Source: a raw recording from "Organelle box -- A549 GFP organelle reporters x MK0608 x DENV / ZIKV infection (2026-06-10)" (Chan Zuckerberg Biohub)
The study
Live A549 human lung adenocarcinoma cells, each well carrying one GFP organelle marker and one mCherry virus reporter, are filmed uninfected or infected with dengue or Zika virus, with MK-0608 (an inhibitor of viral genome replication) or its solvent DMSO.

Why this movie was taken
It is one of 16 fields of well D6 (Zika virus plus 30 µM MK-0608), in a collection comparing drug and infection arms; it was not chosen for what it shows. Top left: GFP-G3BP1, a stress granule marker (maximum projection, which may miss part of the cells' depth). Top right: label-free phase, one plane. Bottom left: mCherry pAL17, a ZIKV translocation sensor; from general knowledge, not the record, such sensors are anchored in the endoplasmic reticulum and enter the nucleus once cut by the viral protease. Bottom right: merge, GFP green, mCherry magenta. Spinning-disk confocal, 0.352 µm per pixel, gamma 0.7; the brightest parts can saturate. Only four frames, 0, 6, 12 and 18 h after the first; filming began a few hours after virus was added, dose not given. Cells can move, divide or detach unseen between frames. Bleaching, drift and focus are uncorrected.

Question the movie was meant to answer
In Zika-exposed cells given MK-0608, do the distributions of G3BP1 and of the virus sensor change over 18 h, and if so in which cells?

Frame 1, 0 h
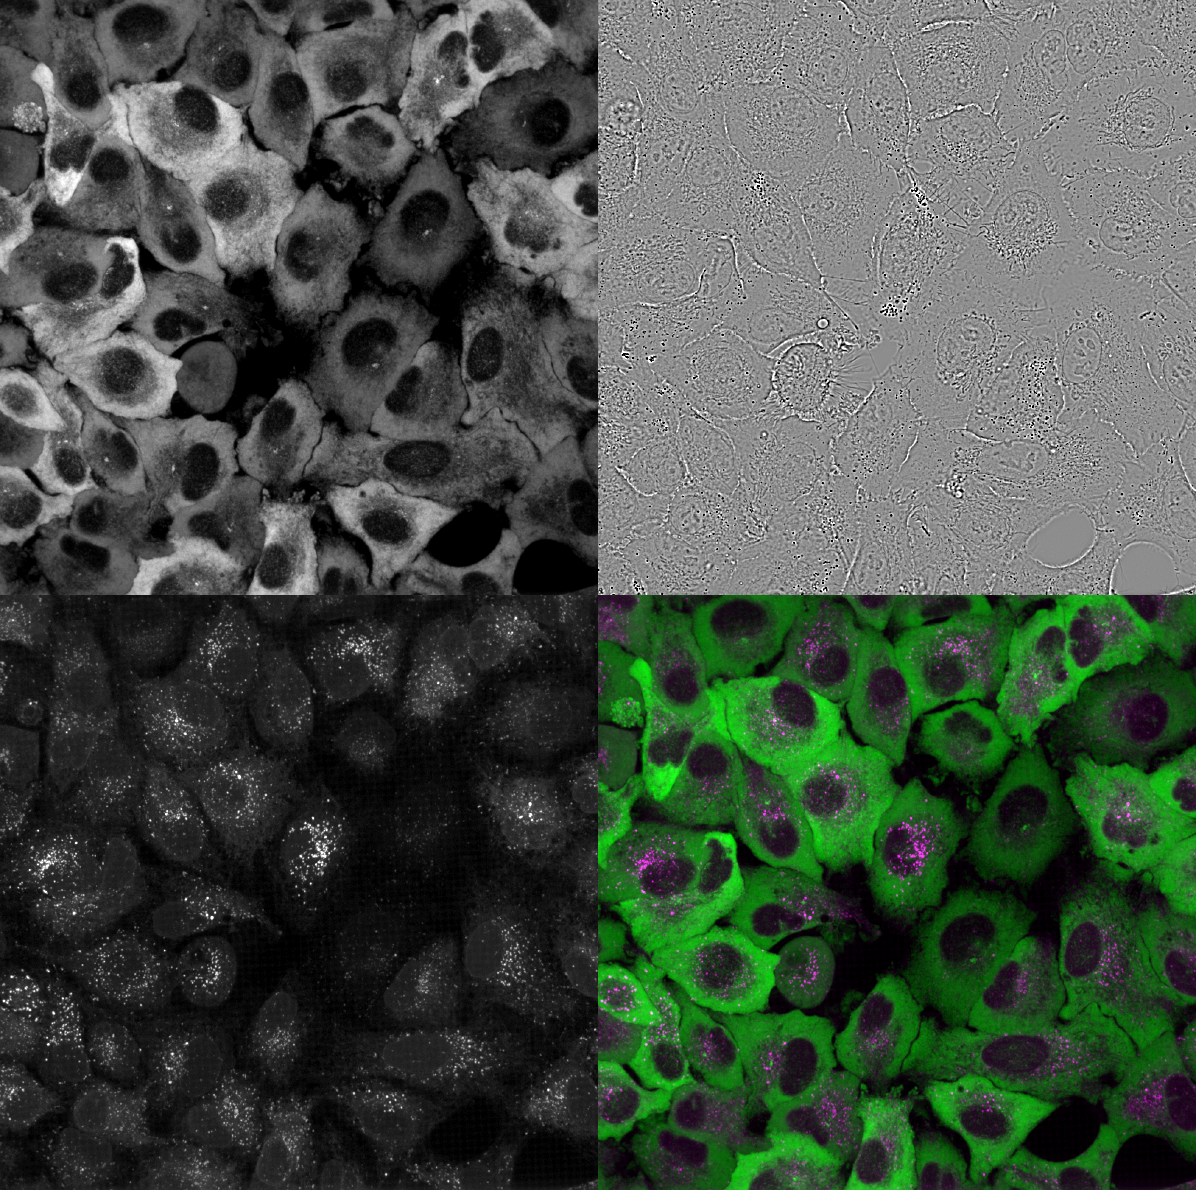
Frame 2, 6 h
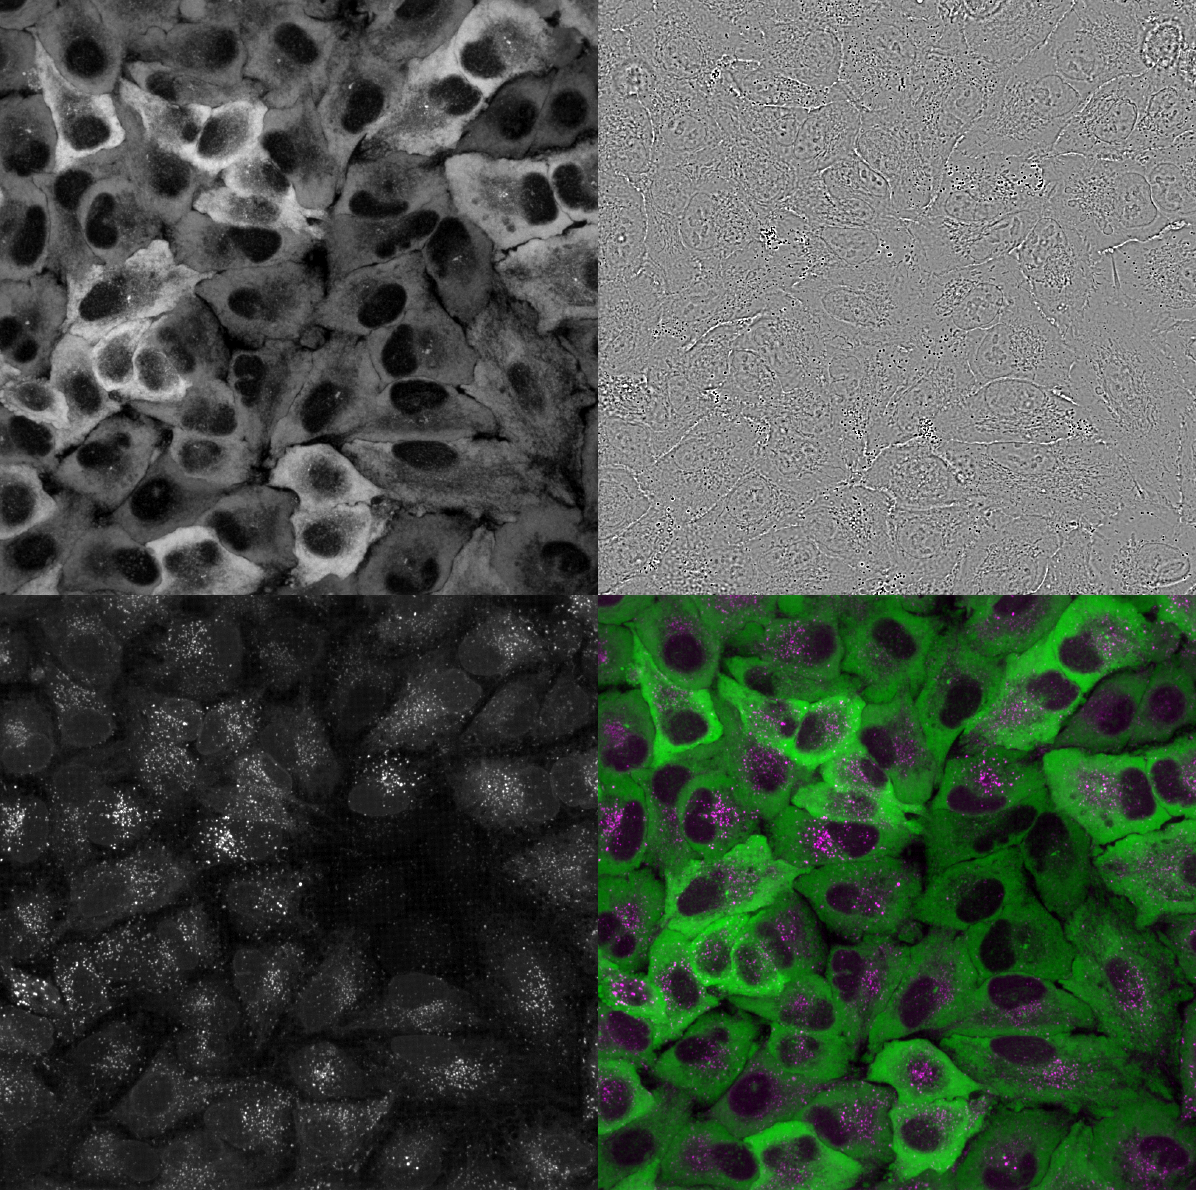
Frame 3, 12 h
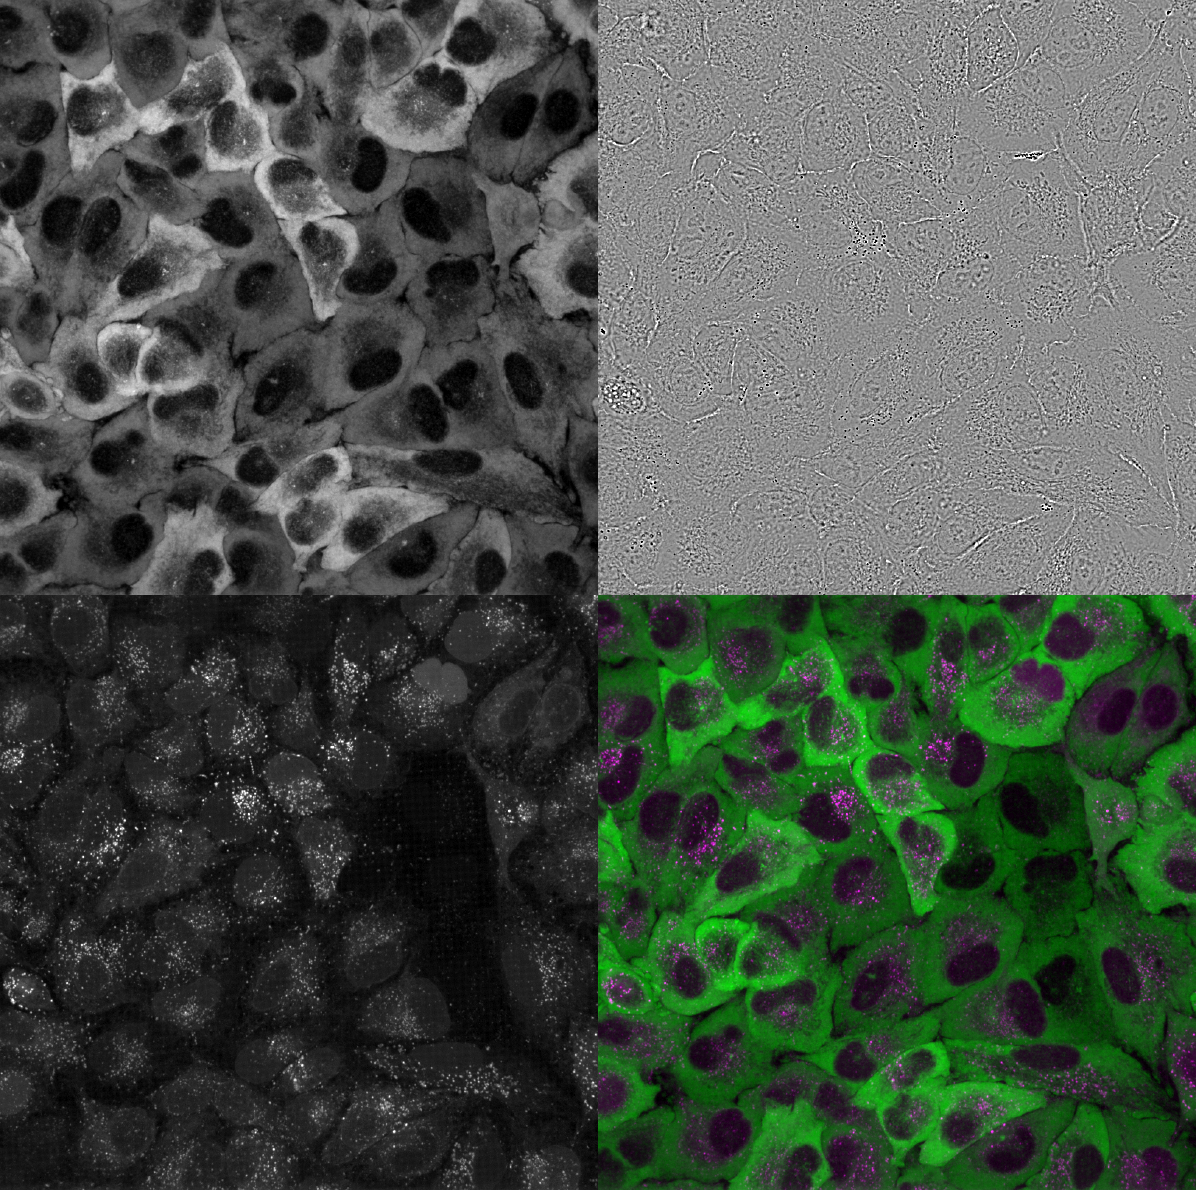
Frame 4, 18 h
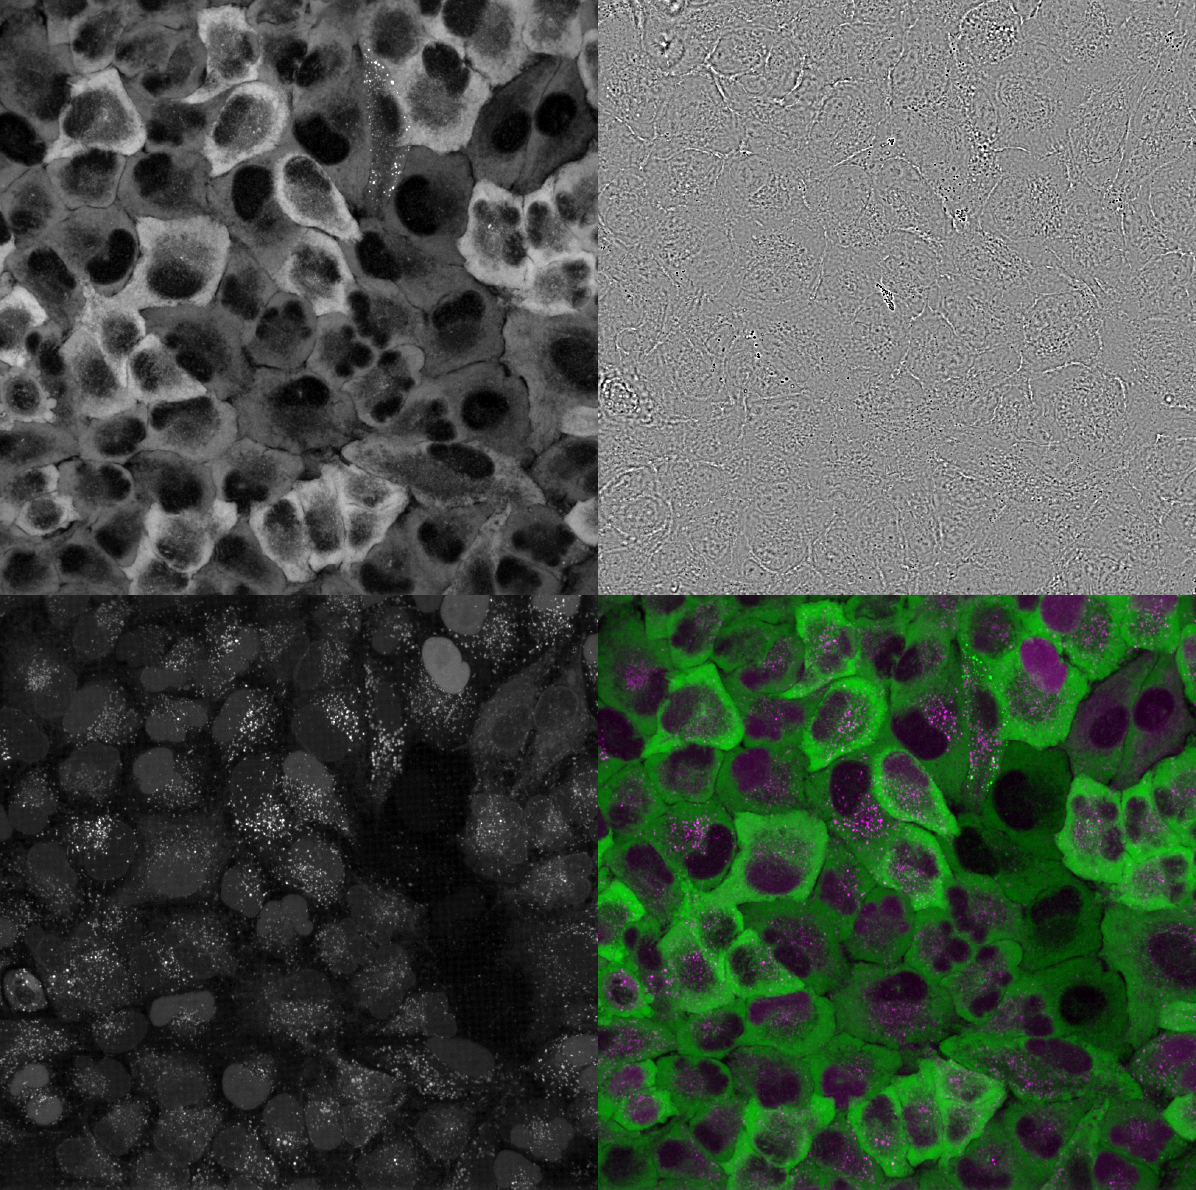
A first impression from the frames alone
One cell releases far more sensor into its nucleus than any other cell, while its G3BP1 stays smooth, despite MK-0608. At 12 h the large nucleus of this cell is already more evenly filled with sensor than its neighbours. At 18 h apparently the same cell is brighter still and is an outlier over the other nuclei. An ER-anchored sensor should fill the nucleus only after cleavage, so viral protease is the likely cause. One strongly positive cell among many faint ones suggests a rare escape: replication that began before the drug took hold, poor drug uptake or activation to the triphosphate, a high incoming dose, or a resistant genome. Its smooth G3BP1 suggests that strong protease activity does not require visible stress granules, or that the virus suppresses them. High sensor expression could exaggerate the difference.

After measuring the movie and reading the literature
Brightest of many cells in a later infection wave
One cell that looked like a rare escape from an antiviral drug is the earliest and brightest of at least 18 cells in its field whose nuclei fill with the virus sensor by 18 hours, a change that came sooner in the one untreated infected field examined and was nearly absent in two uninfected fields.

The first reader saw one G3BP1-bright cell with exceptional virus sensor in its nucleus, in Zika-exposed cells given MK-0608, and read it as a rare escape from the drug. The decisive tests (cleavage-dead sensor, viral RNA or protein, sequencing, replicate wells) cannot be run on these movies.

The cell is real. Followed by its bilobed nucleus and bright neighbour, its nuclear sensor rises from 15 to 19, 42 and 59 over 18 h. At 18 h it is the brightest clean nucleus in its field, 66 against 45 for the next, unsaturated, and a statistical outlier there (z 5.6).

It is not alone, however. The strict filter finds 18 filled nuclei in this field at 18 h, and 30 and 17 in two other fields of the well, whose top cells read 69 and 63. At 40 or more, above every false detection seen, there are 15 of 65, against 0 of 14 detections in eight uninfected frames. The adjoining cell rises about one frame later. The one Zika+DMSO field opened fills earlier and wider: 11 nuclei at 6 h, 39 at 12 h, 48 at 18 h.

The best account is that this cell leads a broad wave that the drug delays, by some 6 to 12 h if both wells received equal virus, without abolishing it. The wave is seen; protease cleavage and delay by MK-0608 are inferred from one well per arm. Why this cell leads is untested, and a resistant genome is unnecessary.

Smooth G3BP1 is common among filled cells: 18 of 31 filled nuclei (30 or more) in the drug fields lack foci, and 9 of 21 then 9 of 35 in DMSO at 12 and 18 h. Fields of the drug well differ sharply, 0 of 7 with foci here but 10 of 16 in D6_4. The one obvious foci-bearing cell in the main field has an unfilled nucleus, so the two signals can separate both ways.

Maximum projection could hide foci outside its depth, or add overlying sensor to a nucleus (whether mCherry is projected is not stated). The flat, sharp-edged nucleus, nearly seven times its surround, argues against the latter. Six-hour gaps hide the order of events.

The record has no paper. The nearest known result is the dengue ER-anchored reporter of PMC9640912, with PMC4862633 for the drug, PMC6613768 for scarce granules and PMC10653888 for late eIF2alpha phosphorylation in A549 cells. Only the combination is left as new; eight searches do not prove absence.

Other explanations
1. Rare escape by a resistant genome or drug-refractory cell. For: z 5.6 and a 1.5-fold gap in its own field. Against: many cells fill in all three drug fields, and the other two have top cells at 69 and 63. Not tested by sequencing. About 0.05 as the reason for this cell.
2. High sensor expression or a thick cell exaggerates an ordinary infection. For: the cell is G3BP1-bright; its neighbour also. Against: nuclear sensor correlates only weakly with surrounding GFP (rho 0.39, 0.32, -0.05 in drug fields, the first two not significant; 0.30, p 0.04 in DMSO at 18 h), and its nucleus was ordinary at 0 and 6 h. A partial contributor, about 0.4; compatible with the best explanation.
3. Non-viral filling (division, nuclear damage, drug toxicity, dying cell). Against: near absent in uninfected wells with and without drug; cell flat and intact. About 0.05.
4. Display, bleaching, focus, saturation or projection artefact. Against: fixed contrast, unsaturated, flat interior with a sharp edge, dim nuclei (3 to 13) in the same frame. About 0.02.
5. Protease translated from incoming genomes without replication, hence insensitive to a polymerase inhibitor. Not excluded; the late rise (12 to 18 h) fits delayed replication better. About 0.15.

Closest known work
Nearest: PMC9640912 (opened in passages). Same: ER-anchored flavivirus protease reporter entering the nucleus, live, single cell; dengue-infected cells start at about 8 h, rise linearly, half-maximum about 14 h; mock cells do not rise. Differs: dengue, U2OS, no drug, no G3BP1.
PMC4862633 (opened in passages): 7DMA (MK-0608) against Zika in Vero cells; it blocked viral antigen at the higher dose shown and kept most potency if added up to about 10 h. Time-of-addition used 178 µM, above the 30 µM here. Differs: bulk or fixed assays.
PMC6613768 (opened in passages): 1 to 25% of Zika-infected Huh7 cells contain granules depending on the marker, so smooth G3BP1 is expected. Differs: fixed, no inhibitor.
PMC10653888 (opened in passages): in infected A549 cells eIF2alpha phosphorylation comes after 12 h, peaks at 24 h, and depends on PKR; consistent with late foci.
PMC5826272 (opened; only abstract passage used): extreme cell-to-cell heterogeneity of dengue and Zika RNA. Differs: sequencing, no drug.
PMC10627821, PMC9382109 (search results only): heterogeneous replication of another virus; weaker drug effect on ongoing hepatitis C infection.
Left as new: only the combination, sensor timing with MK-0608 and G3BP1 in the same live cells.

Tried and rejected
GFP-dark segmentation picked up gaps and lost lobed nuclei. A first sensor-based segmentation missed the target at 18 h and found 2 to 8 objects per uninfected frame. A looser version counted cytoplasmic puncta in every well, up to 59 in uninfected frames, and gave no useful contrast. The strict filter finds the target and the obvious DMSO positives; it was chosen after seeing these failures, and it still misses many lobed nuclei, so counts are minimums.
Results that limit my reading: the target is an outlier in its field (z 5.6); the share with foci differs sharply between fields of the same drug well (0/7, 10/16, 3/8), so this field is not typical; foci counts depend on threshold (at the strictest, D6_4 6/16, D6_9 2/8, DMSO 7/21 and 15/35). A different count (5 or more spots, smaller area) checks of 18 positives in the main field, both looking like perinuclear speckles. At matched nuclear level (45 to 100) foci were 5/11 with drug, 4/7 and 11/14 in DMSO at 12 and 18 h: no clear drug effect.
Total sensor in a 45-px disc rose from 115k to 204k for the target, but includes neighbours, so no per-cell nuclear fraction is claimed. Drift, focus and bleaching were not corrected.

